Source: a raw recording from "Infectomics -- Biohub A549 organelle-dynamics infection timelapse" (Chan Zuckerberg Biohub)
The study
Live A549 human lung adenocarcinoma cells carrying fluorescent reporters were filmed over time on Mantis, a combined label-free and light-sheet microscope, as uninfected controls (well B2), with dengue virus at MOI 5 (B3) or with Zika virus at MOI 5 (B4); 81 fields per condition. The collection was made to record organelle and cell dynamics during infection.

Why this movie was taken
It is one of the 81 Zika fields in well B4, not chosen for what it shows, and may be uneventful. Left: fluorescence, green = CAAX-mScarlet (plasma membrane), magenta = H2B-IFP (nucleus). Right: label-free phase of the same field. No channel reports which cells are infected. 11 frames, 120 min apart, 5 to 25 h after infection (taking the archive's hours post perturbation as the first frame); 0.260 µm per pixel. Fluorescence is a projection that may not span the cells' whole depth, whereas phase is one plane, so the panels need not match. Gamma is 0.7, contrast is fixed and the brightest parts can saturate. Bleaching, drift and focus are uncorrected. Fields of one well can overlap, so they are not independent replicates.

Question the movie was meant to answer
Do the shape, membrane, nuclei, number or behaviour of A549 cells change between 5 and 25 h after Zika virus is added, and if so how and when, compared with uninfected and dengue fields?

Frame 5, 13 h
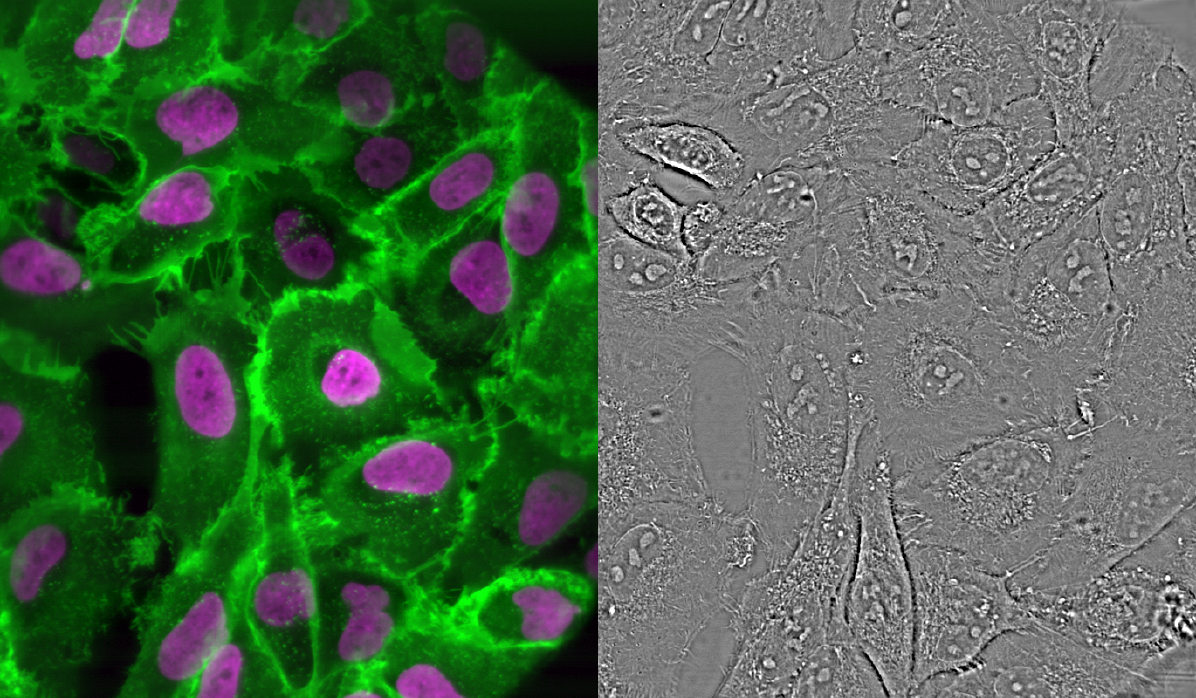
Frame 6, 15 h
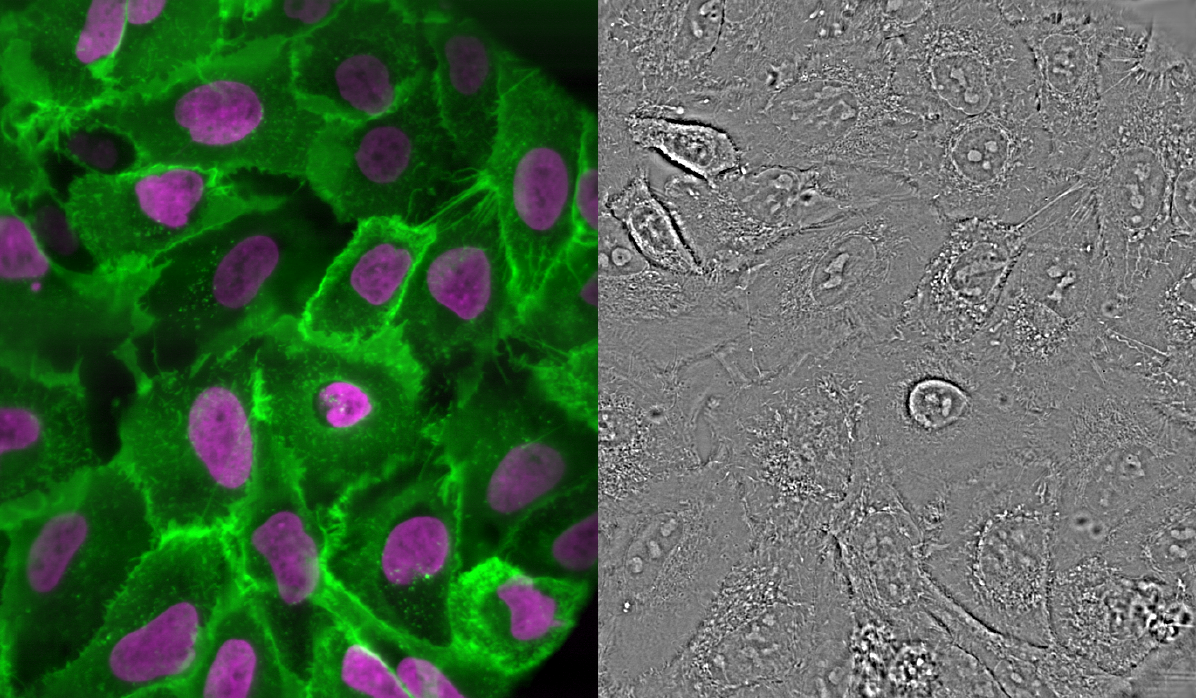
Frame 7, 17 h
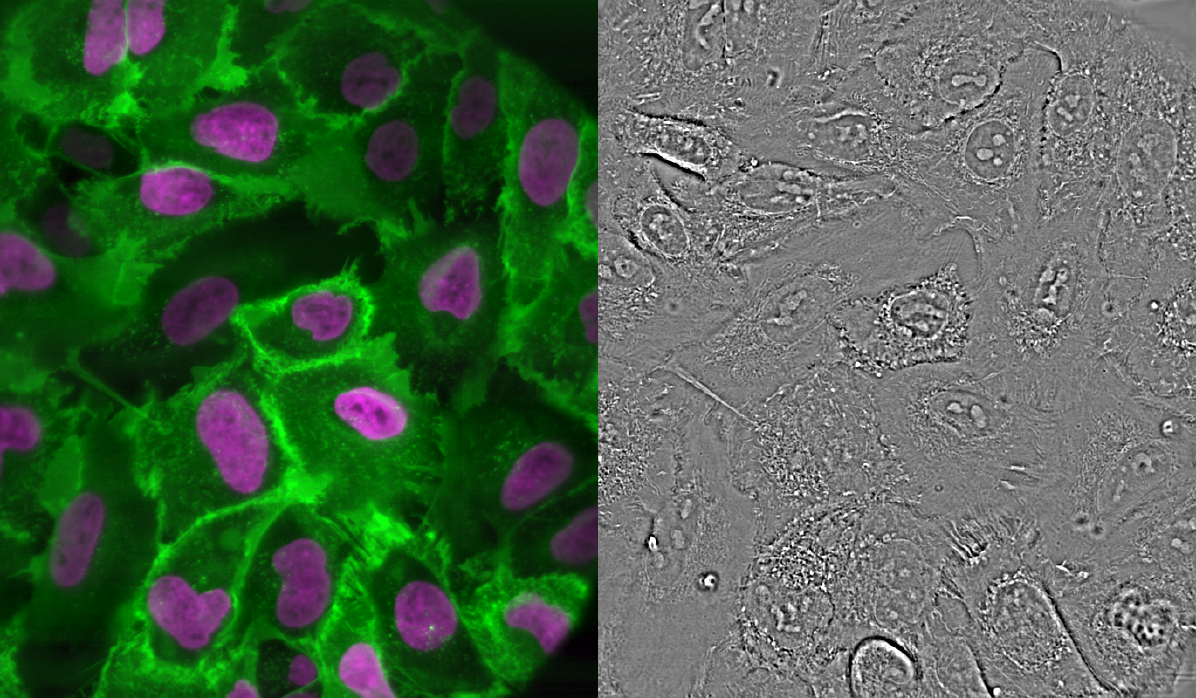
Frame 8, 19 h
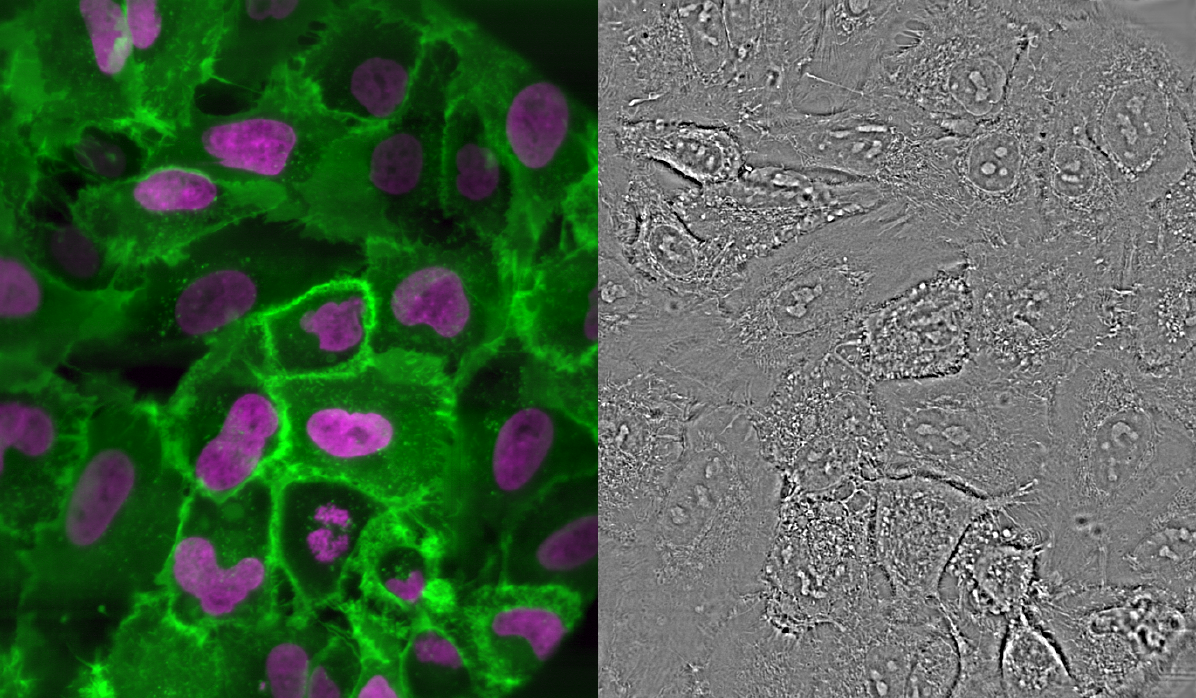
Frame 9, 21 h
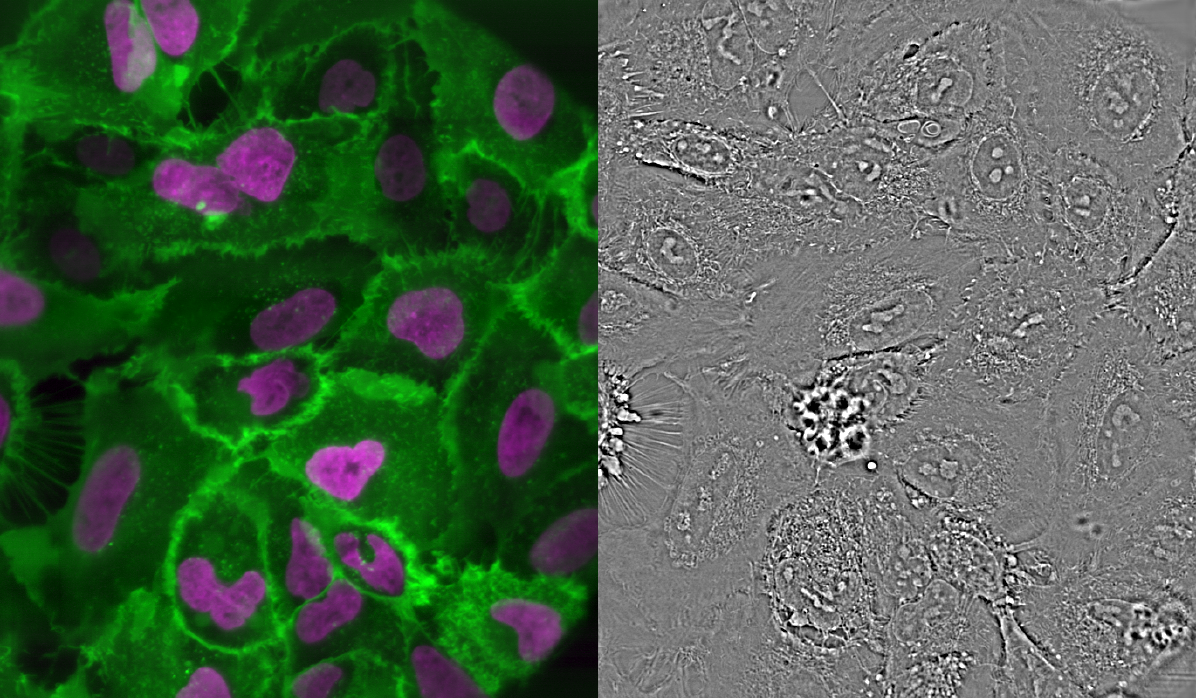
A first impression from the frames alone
Nuclei are drawn in under a refractile rim, then relax within one or two frames while the cell stays flat. Seen: each nucleus loses a large part of its projected area, CAAX puncta gather beside it, phase shows a sharp refractile perinuclear rim (15 h and 23 h), and the next frame shows a broad oval nucleus again. The dim cell's earlier 13 h indentation also relaxed by 15 h. H2B did not become denser, so condensation is unlikely. Inference: a perinuclear contraction or local swelling pushes part of the nucleus out of the projected depth and is then released. Mitosis and early death do not fit a flat cell that recovers. An uninfected cell did the same, so this is probably general A549 behaviour, but the mechanism is unexplained.

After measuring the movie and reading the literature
Nuclei briefly look smaller, then recover
In three cells, one of them uninfected, the nucleus seen from above lost roughly a third to a half of its area under a sharp bright edge and was broad again two hours later while the cell stayed flat; whether it truly narrowed or partly left the imaged depth is unresolved.

Two tests that would decide the matter cannot be run here: nuclear volume from z-stacks, and the cytoskeleton or ER. The cause is therefore untested, and a measurement made late in the work came out partly against my preferred reading.

What is seen is narrower than the original note. Projected nuclear area falls under a refractile rim and recovers in 3 of 4 measured episodes: the bright cell at 15 h (163, 105, 172 um2), the dim cell at 23 h (236, 128, 195) and an uninfected cell at 21 h (256 at 17 h, 152, then 277). The fourth, the dim cell at 13 h, is a notch without a rim. H2B did not become denser in 4 of 4. Median nuclei in the same frames do not dip, and saturation is negligible. The rim is not specific, since normal-sized nuclei in the dengue field carry one.

Gathering of membrane puncta is not general. Large notches exist in 2 of 4 episodes and hold 7 and 5 puncta, more per area than the surrounding ring; the bright cell's small notch holds none by this measure, and its puncta count over the nucleus does not rise.

Does the nucleus narrow, or leave the imaged depth? For narrowing, a phase outline agrees with the H2B patch in one nucleus. Against, that same nucleus has a 24 um2 dim H2B lobe beside the main patch, absent or small in flanking frames, the notches retain 34-40% of peak H2B, and in the other two cells the rim lies outside the dented H2B edge. Projection alone could create part of the area and summed-signal loss: depth may be truncated, and a maximum-type projection of a taller nucleus would lose summed signal. Phase is one plane. Two-hour sampling also hides duration. Projection cannot easily explain the accompanying phase rim, so some local shape change is real.

Elsewhere, 1 of 5 movies has the full sequence, 2 have partial versions, 2 none. The dengue case shrank from 200 to 72 um2 but regained only 131, which weakens full reversibility. Automatic counts were mostly mitoses, overlaps and split masks, so conditions cannot be compared. Zika is not required for the class, though infection of the two focal cells is unknown.

I favour a transient local change in nuclear shape or height (about 55%), with partial loss from the projected depth next (about 30%). The dataset record reports nothing of this. The nearest opened paper is PMC10338514, on reversible inward nuclear fluctuations near prophase; only the large size, the rim and the lack of mitosis, in three cells, remain as possibly new.

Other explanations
(1) Part of the nucleus tilted, thinned or left the projected depth, the first reader's inference: about 30%, and may coexist. For: summed H2B falls 38-48%; dim lobe in B. Against: phase outline in B, single plane only.
(2) Late G2/prophase dents: about 3%. Against: no condensed chromatin, no division of A by 25 h.
(3) Osmotic or volume loss: about 4%. Against: H2B not denser, neighbours unchanged; volume not measurable.
(4) Debris or another cell overhead: about 4%. Debris gives similar rims over unchanged nuclei; here the rim follows the cell's CAAX void and surrounds its nucleoli.
(5) Early death: about 2%. Against: recovery, flat cell.
(6) Zika replication compartment as the general cause: low. Against: the uninfected cell and release within 2 h. It cannot be excluded as a contributor in A or B because infection is unmarked.
(7) Global focus, gain, bleaching or segmentation: about 2%. Light stress: not testable.

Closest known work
Nearest opened: PMC10338514 (passages), reversible inward nuclear shape fluctuations in late G2/early prophase. Same: transient, recovering dents. Differs: small, linked to chromatin condensation and away from centrosomes; here the area loss is large with no mitosis.
PMC11647624 (passages): vimentin in nuclear concavities; needed for TGFb-induced dysmorphia in A549. Same: cell line, perinuclear material. Differs: fixed staining in the passages read; no reversible episode.
PMC12868199 (passages): perinuclear actin rims of 1-5 min after force. Differs: actin readout, minutes.
PMC13288479 (passages): Zika/WNV replication vesicles beside the nucleus in A549. Differs: grows with infection; ours is also in an uninfected cell and reverses.
PMC12237251 (passages): engineered reversible vimentin clustering; no such nuclear episode in the passages read.
PMC7262599 (opened, three words searched, no match).
PMC5527285 (not opened; abstract): actomyosin and cancer nuclear dysmorphia.
Left as possibly new: only the combined sequence (large reversible area loss plus phase rim in spread interphase A549), in 3 cells.

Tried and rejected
Automatic census: 39 single-frame area drops versus 8 reverse hits in 723 tracked triplets, 6 movies; on inspection most were mitoses, overlaps, edge cuts or split masks, so no rate is claimed. It did detect the focal A 15 h, B 13 h and B 23 h episodes, but missed the uninfected one, whose 19 h frame was already shrunken. Phase-rim ranking (A 10th, B 31st of 1113 nuclei) is not specific. A general puncta-in-notch mechanism was dropped after a check (2 of 4). My earlier claim that H2B and phase outlines agree was narrowed to one nucleus, since A and the uninfected cell do not show it. A Zika-specific reading is rejected for the class, not for each cell.

